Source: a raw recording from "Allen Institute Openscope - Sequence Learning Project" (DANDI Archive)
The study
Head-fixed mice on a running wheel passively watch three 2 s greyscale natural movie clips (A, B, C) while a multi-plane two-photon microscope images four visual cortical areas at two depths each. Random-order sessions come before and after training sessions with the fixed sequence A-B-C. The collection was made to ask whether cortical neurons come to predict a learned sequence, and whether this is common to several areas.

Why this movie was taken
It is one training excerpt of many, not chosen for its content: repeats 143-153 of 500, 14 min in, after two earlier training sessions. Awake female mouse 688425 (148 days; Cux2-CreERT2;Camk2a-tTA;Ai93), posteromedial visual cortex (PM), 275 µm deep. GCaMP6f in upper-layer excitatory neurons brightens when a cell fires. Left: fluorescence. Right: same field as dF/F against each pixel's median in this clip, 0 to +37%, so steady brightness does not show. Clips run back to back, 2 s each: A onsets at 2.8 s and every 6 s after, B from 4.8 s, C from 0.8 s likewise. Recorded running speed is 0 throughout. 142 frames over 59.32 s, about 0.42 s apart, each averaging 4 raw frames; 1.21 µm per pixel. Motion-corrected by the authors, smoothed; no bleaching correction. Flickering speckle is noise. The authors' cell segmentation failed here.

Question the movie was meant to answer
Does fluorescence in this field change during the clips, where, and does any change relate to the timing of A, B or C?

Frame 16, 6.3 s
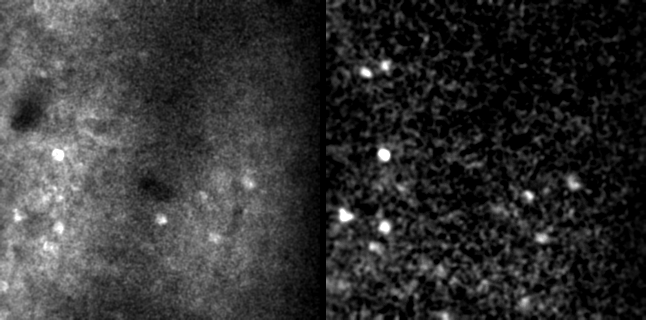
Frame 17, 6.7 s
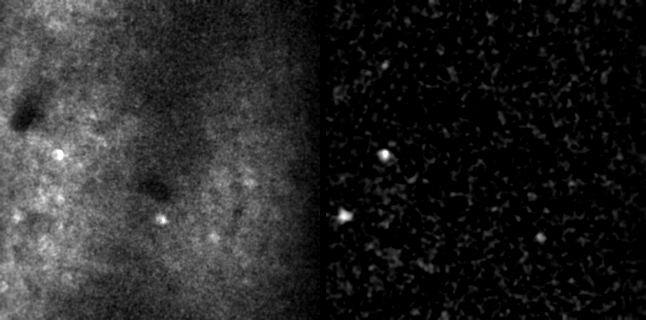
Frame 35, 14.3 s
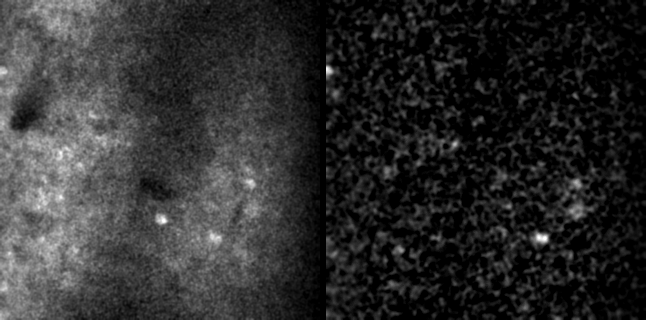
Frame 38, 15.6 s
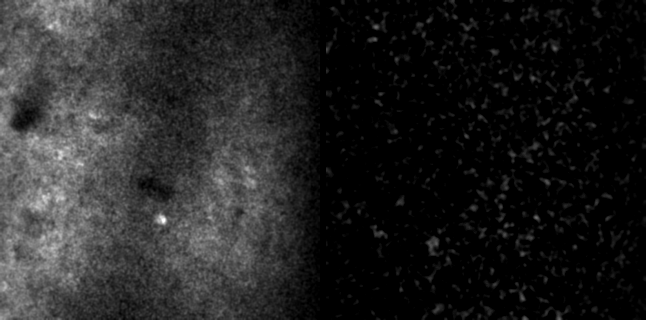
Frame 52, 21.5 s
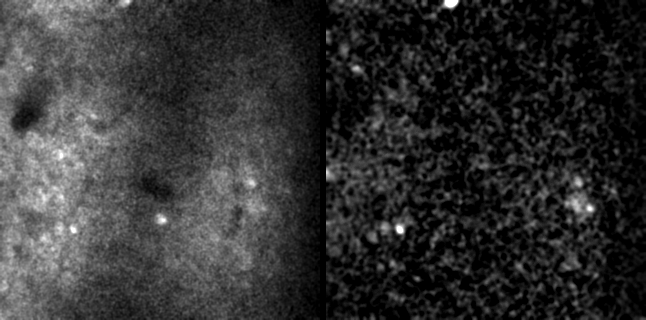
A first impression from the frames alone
A sparse neuron marks one moment late in A and is silent otherwise. The neuron brightens 1.4-1.8 s into A in seven of ten passes (4.2, 10.5, 22.3, 34.5, 40.4, 46.3, 52.6 s) and was not clearly raised at any other phase. The rest of the field fires irregularly, so this narrow timing is unlikely to be chance. A visual feature late in A is the simplest cause. The failures (16.4 s, the A from 26.8 s, 58.5 s) and the weak pass (46.3 s) show that the response is gated as well as tuned. Anticipation of B is possible in this fixed order, but the summary's matched random-order recording favours A's content.

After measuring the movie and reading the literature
One neuron flags a late moment in clip A
A single nerve cell in a mouse's visual cortex lit up about 1.6 seconds into the same short film in eight of ten showings and at no other time, and the matching spot did the same in four of nine showings in a random-order recording two days earlier, so its firing follows what is on the screen and does not need the usual next clip.

Not testable here: eye position, pupil, the full 500 repeats, and which feature of A matters. The claim concerns one cell in one mouse.

The cell is real. It sits at the edge of the dim band, next to densely labelled tissue. It brightens in eight of ten A passes, by 13 to 49%, and all 13 frames above three noise SDs lie 1.4-2.25 s after A onset. Outside late A, no frame exceeds z 2.5 and one exceeds z 2. The first reader counted seven passes and called 16.4 s a failure; it is a weak response. Chance does not explain the timing (0 of 2,000,000), nor do motion, neuropil, repeated frames or saturation. Frame averaging blurs the latency and can hide weak events, but cannot make an A-only response. The field is less irregular than stated: four other spots also pass the test, on four events each.

The deciding test is the random-order movie from the same mouse two days earlier. The registered spot brightens late in four of nine A clips, at 1.48-1.69 s, and starts no event in 21 other intervals. It is the only one of 176 active spots there with every event in late A. The next clips were A, A, C and grey, so B need not follow. This supports A's content as the cause. Against it: five A clips fail, including all three preceded by C, and registration is weaker for this day (patch r 0.81, baseline 1.02 against 1.12). A stereotyped eye movement or pupil change remains open.

'Gated' is a description, not a finding. Four correlations with response size are non-significant at n=10, and variable spiking would do the same. The lower random-order rate (p 0.17) is confounded with running and day.

Three days earlier, in the first training session, the spot is silent in nine of nine windows although the plane matches closely. That could be drift, learning, depth or selection; the unselected comparison, 4/9 against 0/9, gives p 0.08. A second late-A cell from that day weakened later but did not vanish, so I drop the handover idea.

Sparse, timed episodes with unstable gain are the published description in mouse V1 (PMC8397750); peaks come and go between sessions (PMC8397766); movie-fields are common in AM-PM (PMC10619982). What remains is one PM example that keeps its time when the clip order is shuffled. No source paper was found.

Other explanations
1. Anticipation of B: predicts loss or shift when B does not follow. All 4 random-order responses kept their phase with A, A, C or grey next. Rejected as the main cause; a learned expectation fired off by A's own content, or a training boost in gain, is not excluded. About 4%.
2. Chance lock: 0 of 2e6, and unique among 176 spots in a second movie. <1%.
3. Motion, focus, neuropil or display artefact: no shift, nearly flat annulus, no saturation, one soma. Averaging 4 raw frames and the 0.42 s interval blur latency to about half a second; rescaling and the median baseline change size. None can create an A-only response, but weak events below about +10% could be lost. The 59 s excerpt limits the counts. <1%.
4. Stimulus-locked eye movement or pupil change late in A: untested. About 7%.
5. For day-145 silence (0/9): drift or emergence, a small depth difference, or selection of a cell because it fires on day 148. Plane is close (patch r 0.94; 13 of 23 active spots shared against 22% at offsets). Fisher 8/10 vs 0/9 p 0.0007 is inflated by that selection; unselected 4/9 vs 0/9 gives p 0.08. Cannot tell.
6. Lower rate in random order (p 0.17): running, day and order all differ. Cannot tell.

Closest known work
NEAREST: PMC8397750 (opened, passages). Mouse V1 L2/3, repeated natural movie: sparse, brief episodes with stable timing and unstable gain. Same: precise time, variable size. Different: V1, one clip. What is left as new: one PM cell keeping its time when the order of clips is shuffled.
PMC8397766 (opened, passages): V1, movie response peaks emerge and disappear between sessions. Same: silent on day 145, active on 146 and 148. Different: V1, weeks.
PMC10619982 (opened, passages): probes; most AM-PM neurons have movie-fields, and tuning is intact in immobile mice. Same: a movie-field in PM. Different: usually several fields in a 30 s movie, and frames were scrambled, not whole clips.
PMC10849505 (opened, passages): V1 L2/3 trained on ABCD sequence; sparser and more stimulus-locked responses, plus omission responses. Different: V1, and here the next clip does not matter.
PMC9481246 (not opened; abstract only): behavioural variability contributes to drift.

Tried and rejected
Gating by field activity or brightness: four correlations, none significant, n=10. Effect of the preceding clip in random order (after C 0/3, otherwise 4/6): p 0.17, and the main movie has 8/10 with C always before A. Finding the cell on day 145 at offsets up to 6 px: the four offsets with the highest means had no pass above z 3.5; the z>3 frames there, 1 in the ROI and 1 in the smoothed map, are not in late A.
CORRECTION to my earlier draft: a second day-145 cell at (146,226), late A with 8 of 8 smoothed events near 1.45 s, was said not to fire late in A on day 146. Its spot does exceed z 3 late in A in 2 of 9 passes there (3.5, 4.5) and in 1 of 10 on day 148 (5.2). So it weakened; a handover between cells is dropped.

